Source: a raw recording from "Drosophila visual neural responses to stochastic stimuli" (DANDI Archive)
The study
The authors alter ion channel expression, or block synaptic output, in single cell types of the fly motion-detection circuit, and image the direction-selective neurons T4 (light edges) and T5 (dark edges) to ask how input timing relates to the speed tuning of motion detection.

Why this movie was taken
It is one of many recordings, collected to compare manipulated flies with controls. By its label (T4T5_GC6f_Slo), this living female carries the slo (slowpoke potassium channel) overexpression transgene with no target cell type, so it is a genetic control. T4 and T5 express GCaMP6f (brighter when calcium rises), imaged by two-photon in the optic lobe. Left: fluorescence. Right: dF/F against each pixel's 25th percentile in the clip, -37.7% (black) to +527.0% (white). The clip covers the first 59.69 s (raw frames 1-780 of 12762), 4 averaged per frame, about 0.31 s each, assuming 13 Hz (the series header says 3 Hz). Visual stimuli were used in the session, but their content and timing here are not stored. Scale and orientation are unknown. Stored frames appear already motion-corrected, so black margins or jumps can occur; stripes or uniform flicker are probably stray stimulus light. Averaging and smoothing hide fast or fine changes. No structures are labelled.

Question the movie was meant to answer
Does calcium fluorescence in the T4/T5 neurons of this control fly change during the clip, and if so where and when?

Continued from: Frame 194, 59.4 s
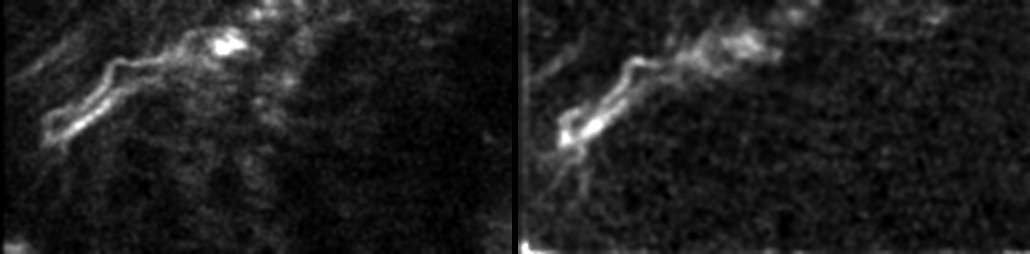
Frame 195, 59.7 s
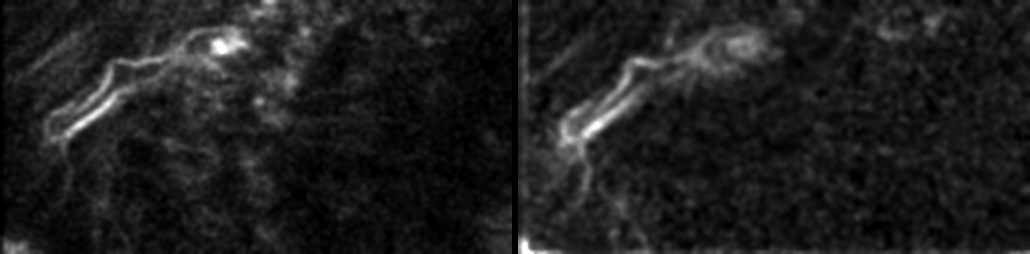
T4/T5 calcium keeps falling in this group, but the clip ends with several processes still well above baseline. The bright spot at the hairpin's bend drops and the inner neighbour's peak narrows, while the band's compact portion falls to a weaker, ring-like signal. Clearance is probably overtaking calcium entry. However, the neurites and puncta sharpen in fluorescence over this single step, and the band's core stays bright there, so a focus shift probably accounts for part of the drop.

The fine branch beyond the bend becomes clearer and longer as the shafts dim, and another thin process appears beyond it. This weakens my earlier suggestion that the branch had cleared its calcium first; it more likely moved out of focus and back. The branch now meets the bend and inner neighbour at one point, so these may be parts of one cell, though crossing neurites could look the same. Most other neuropil remains near rest.

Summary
T4 and T5 neurons compare delayed inputs from neighbouring points in visual space and, from other work, respond most to motion in their preferred direction. Calcium channels then open, and GCaMP6f reports the calcium rise until pumps and buffers clear it. With no target cell type, the slowpoke transgene should be silent here.

A bundle neurite was strongly raised at 0.3-1.5 s. Three strong episodes followed, beginning near 7.7, 31.7 and 55.7 s. The first recruited a branching neurite, curved neurites and compact distant patches, largely over by 12 s. The second began in compact spots and a band segment, then the kinked neurite and its lower parallel neighbour, with recovery by 35.7 s. The third repeated that sequence and was still decaying at 59.7 s. Between them came weaker, scattered responses (12-18, 24-31, 37-47 s) and lulls at 18.5-22 and 47-52 s.

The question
Yes, fluorescence changes, mainly in these three episodes. Real calcium rises are best supported in the second and third: neurites brightened and faded along steady outlines, the sequence recurred, and tissue that stayed quiet kept nearly the same pattern across both onsets. The first is probably also largely real. Weaker events are probably partly real, whereas the 26.2 s loop could be a focus shift, and edge signals at 29-31 s coincide with movement. Amplitudes are uncertain because thin neurites move in and out of focus and some bright sites reach the top of the scale. Timing points to a repeated visual stimulus, but its content, T4 versus T5 identity and any slowpoke effect cannot be judged from this clip.

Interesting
1. The same neurites respond twice, in the same order. Activity maps of the third episode match the second best at a delay of about 24.6 s (mean correlation 0.78), but match the first poorly (0.25 or less). Another control fly shows responses travelling along a band near 8 and 32 s, with a weaker response at 56 s, and the dimmest areas of both recordings brighten and darken with a similar cycle, probably stray screen light. A shared, repeating moving stimulus is likely. Confidence is high for the match, moderate for the cause. Test: align recordings with stimulus and motion logs.

2. The first episode shares this rhythm but recruits largely different processes. The stimulus may have differed, for example in direction, or the cells' state or imaging plane may have changed. Confidence is high for the difference, low for the cause. Test: compare many repeats with known direction.

3. In the second and third episodes, compact spots peaked 0.6-1.8 s before the neurites. This could mean different cells driven in sequence, or faster calcium handling in terminals or dendrites than in shafts. Confidence is fairly high for the order, low for the cause. Test: sparse labelling with fast volumetric imaging, plus a calcium-insensitive red marker.

